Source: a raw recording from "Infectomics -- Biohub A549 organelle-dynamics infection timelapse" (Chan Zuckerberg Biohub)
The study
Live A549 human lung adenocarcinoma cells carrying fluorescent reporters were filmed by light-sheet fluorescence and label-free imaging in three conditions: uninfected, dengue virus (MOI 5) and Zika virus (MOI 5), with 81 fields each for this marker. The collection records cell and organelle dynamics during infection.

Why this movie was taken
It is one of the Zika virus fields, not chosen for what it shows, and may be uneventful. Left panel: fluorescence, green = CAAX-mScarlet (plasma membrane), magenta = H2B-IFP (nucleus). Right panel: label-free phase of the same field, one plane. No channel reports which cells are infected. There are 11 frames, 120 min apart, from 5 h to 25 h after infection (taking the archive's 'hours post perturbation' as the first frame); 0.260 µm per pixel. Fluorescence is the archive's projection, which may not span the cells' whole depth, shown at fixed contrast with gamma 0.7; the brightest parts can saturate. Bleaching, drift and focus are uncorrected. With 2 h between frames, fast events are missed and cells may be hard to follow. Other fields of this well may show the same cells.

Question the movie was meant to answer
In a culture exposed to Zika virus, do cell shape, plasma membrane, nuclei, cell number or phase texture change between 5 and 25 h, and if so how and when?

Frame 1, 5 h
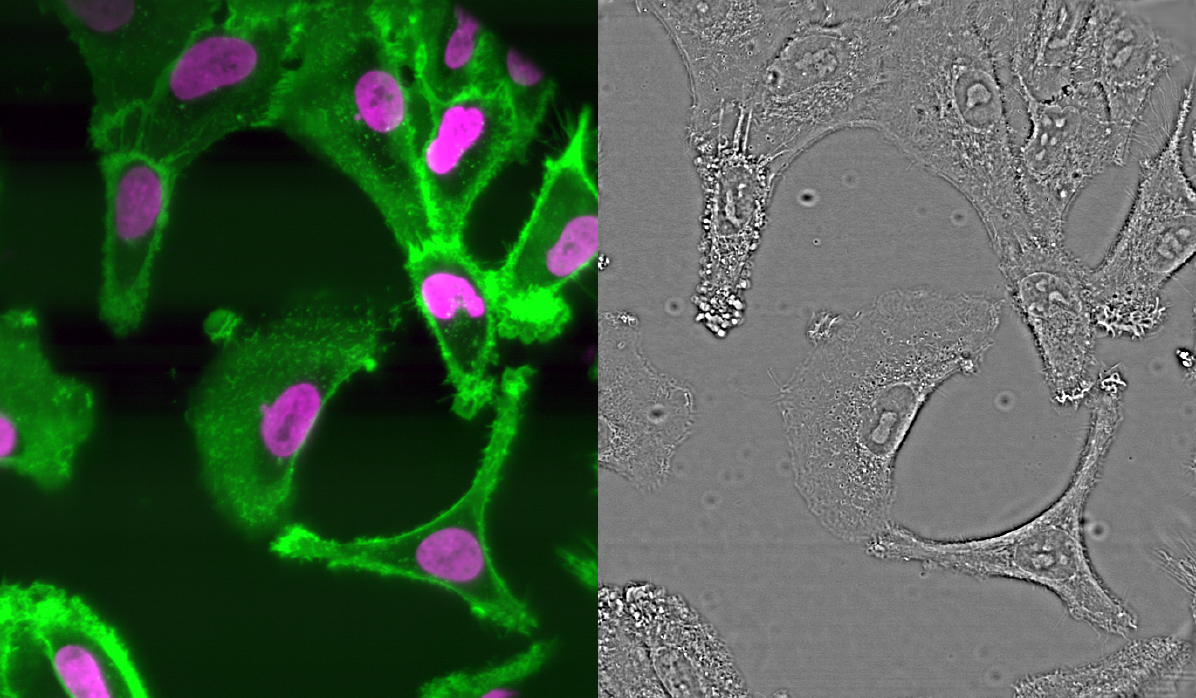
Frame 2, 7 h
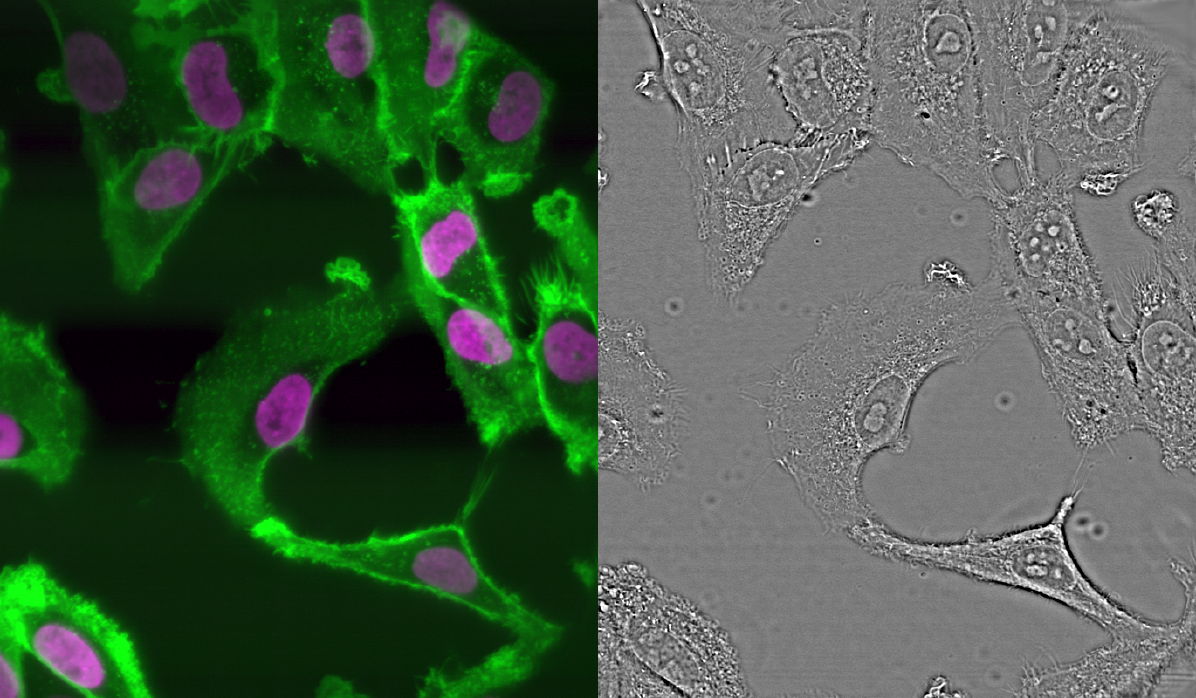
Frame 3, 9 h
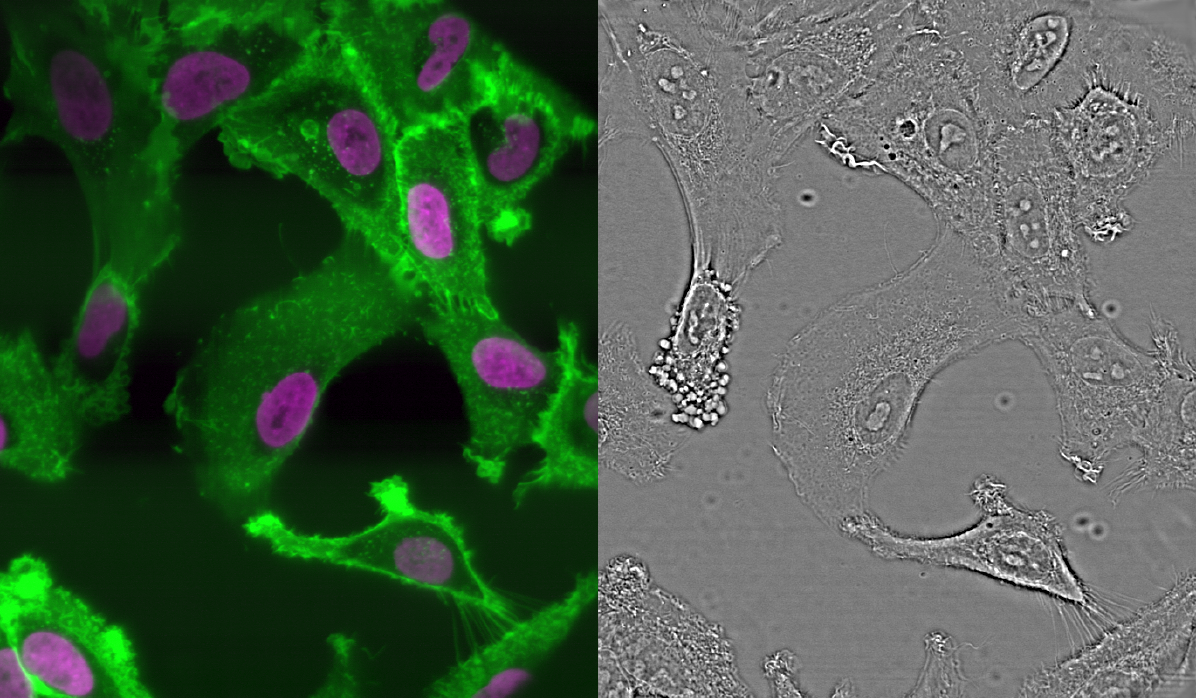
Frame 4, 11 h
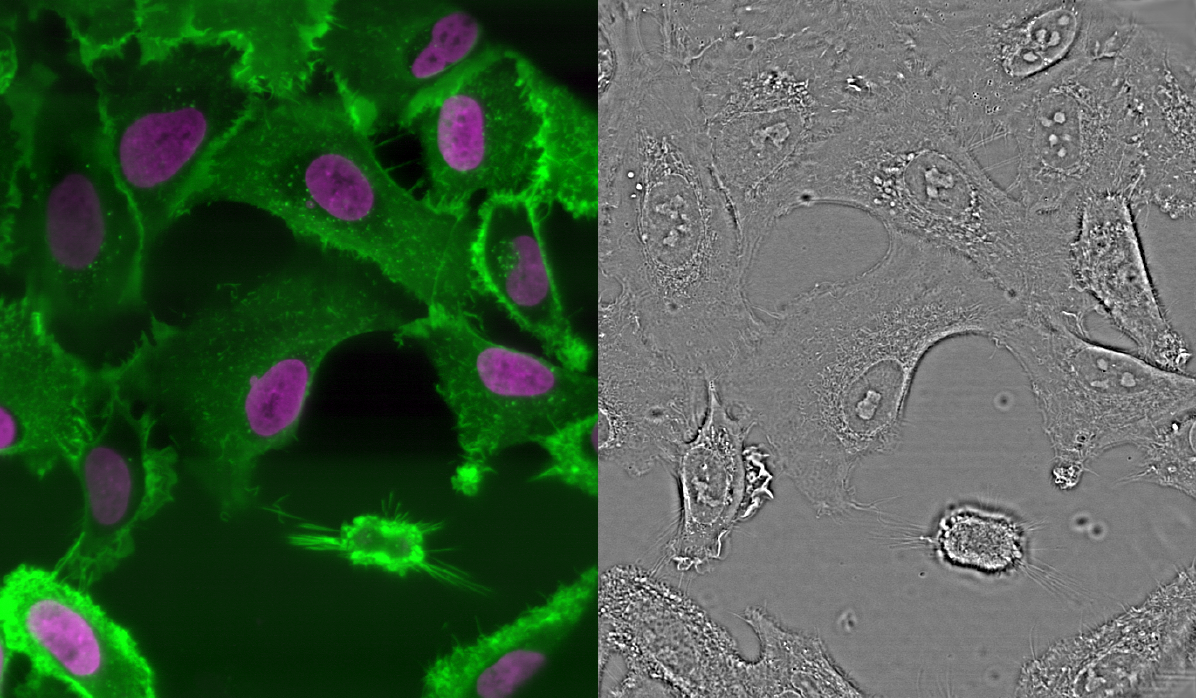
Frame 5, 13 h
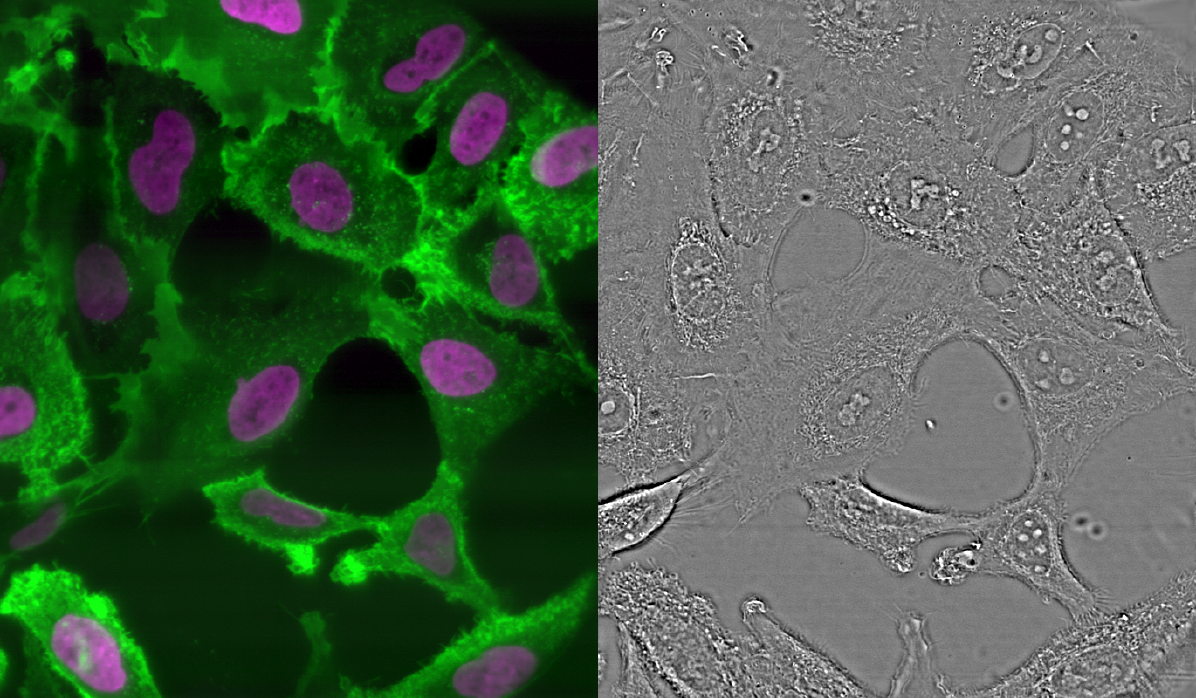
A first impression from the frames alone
One interphase nucleus roughly doubles in projected area without dividing, while H2B rises late. The frames show the same nucleus growing from about 21 by 13 µm to 29 by 19 µm, with nucleoli and smooth interphase chromatin throughout. Its summed H2B rose by about a quarter from 15 to 21 h while a neighbour faded. Most of the visible change comes after 13-15 h. Known causes of nuclear growth are S/G2 progression, flattening and endoreplication; flattening alone should not raise summed H2B. My inference is S/G2 growth, perhaps a G2 delay, because it has not divided by 25 h when another cell with a growing nucleus divided. Infection could contribute but is not reported here.

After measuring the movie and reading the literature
A nucleus doubles in outline without dividing
One cell in a Zika-exposed culture had a nucleus that doubled in outline over 20 hours without dividing; two uninfected nuclei came close to doubling too, and the projected images cannot show whether the nucleus flattened, grew or copied its DNA.

What is seen: one nucleus, recognisable by a side bud, grows from 223 to 463 µm² between 5 and 25 h with no division at 2 h sampling. Growth is steady from 7 h and fastest at 15-19 h. By eye, its cell spreads from a fan to a sheet, and a compact nucleolus becomes several pieces.

What is untested: the cause. Nuclear volume, DNA content, cell-cycle stage and infection cannot be measured here.

The reader argued that a late rise in summed H2B rules out simple flattening. The displayed sum does rise 27% from 15 to 21 h, about 19% more than other nuclei in the field. But the projection itself could produce this. Its type is not stated; profiles are flat-topped, core brightness does not fall as nuclei widen, and the sum follows area with slopes of 0.95 and 0.97. These fit a view that reports local brightness, where a merely flattened nucleus can seem to gain H2B. The case is not proven: flat nuclei also give flat profiles, my tracker favours similar brightness, and a single mitosis did not discriminate. Nor do I have direct evidence of thinning. The rim dimming I first cited disappears when the rim is compared with the adjacent ring instead of the nucleolus-bearing centre. Falling core brightness is the remaining weak hint. The projected area is robust, but a change of outline is not a change of volume.

Controls weaken a viral reading without removing it. Growth of 1.3-fold or more in 10 h is as common in uninfected tracks (15 of 34) as in Zika tracks (9 of 22), with equal medians, and 2 of 11 complete uninfected tracks nearly double over 20 h, although from compact starts. One uninfected nucleus reaches 426 µm² without dividing. Against my reading, all four tracks above 1.65-fold are in Zika fields (4 of 22 against 0 of 34). That cut-off was chosen afterwards, three of the four begin shrunken or compact, and the fields share one well. It merits counting in all 81 fields per condition but does not support a claim now.

The nearest paper I opened, PMC4177564, shows nuclear projected area following cell spreading, including live spreading for up to 24 h; PMC10850064 shows interphase nuclear volume growth. What is left as new is one example in a virus-exposed A549 well. A G2 delay is not shown: no cycle length was measured, and in neural progenitors Zika is reported to cause unscheduled mitotic entry instead (PMC9093132). I judge this ordinary nuclear enlargement, with flattening and growth unresolved.

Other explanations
1. Mainly flattening (about 35% as main driver): for, apparent spreading, falling core brightness; against, size of increase, no rim dimming, no depth data.
2. Mainly S/G2 growth (about 35%): for, steady growth and a 19% excess in summed H2B; against, summed H2B is not shown to measure content, no mitosis follows.
3. G2 delay or endoreplication (about 12%): for, no division and the largest nucleus; against, cell-cycle length was not measured, 20 h is short, and 1 uninfected nucleus (track 19) also enlarges without dividing over 18 h.
4. Zika-driven enlargement (about 9%): for, largest outline and all 4 of the >=1.65x growers are in Zika fields; against, same median and same >=1.3x frequency, near-doubling in 2 of 11 uninfected tracks, possibly non-independent fields of one well, no infection marker.
5. Tracking or focus artefact (about 2%): bud and smooth area series argue against.

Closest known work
Nearest: PMC4177564 (opened in part): cell area and nuclear projected area are tightly coupled, including during spreading on plastic for up to 24 h, and nuclear volume is higher on stiffer gels where cells spread more. Differs: mesenchymal stem cells and other lines, no virus. Left as new: only one A549 example in a virus-exposed well; no new mechanism.
PMC10850064 (opened in part): nuclear volume across the cell cycle, with an average ~2.5-fold fall across division; true volume, other cells, no virus.
PMC6726894 (abstract only): nuclear envelope flattens from G1 to S.
PMC3180452 (opened in part): H2B area and intensity time interphase and mitosis; method only.
PMC9093132 (opened in part): Zika in neural progenitors causes unscheduled mitotic entry without G2/M checkpoint activation, another cell type.
PMC5709411 (opened in part): Zika disrupts nucleoli in neural cells.
PMC9606669 (opened in part): Zika in A549 with DNA-PKcs; returned passages gave no nuclear-size or cell-cycle result.

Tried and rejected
Summed H2B as DNA dose: not usable because the sum follows area and profiles are flat-topped. Rim dimming as evidence of thinning: withdrawn, an effect of the nucleolar hole at the reference point. Mitosis calibration: inconclusive (one event, 73%). Overlapping nuclei as a projection test: inconclusive by eye. Cell-free-gap distance: threshold failed. First tracking run gave no output, redone. Fast Zika tracks other4 14, 18 and 27 treated as doubtful: shrunken or compact starts; uninfected other7 tracks 18 and 19 also start small and may be newly divided cells, so the high-growth counts are soft on both sides. B_4_004008, B_4_006008 and the dengue field were not opened (limit of five).

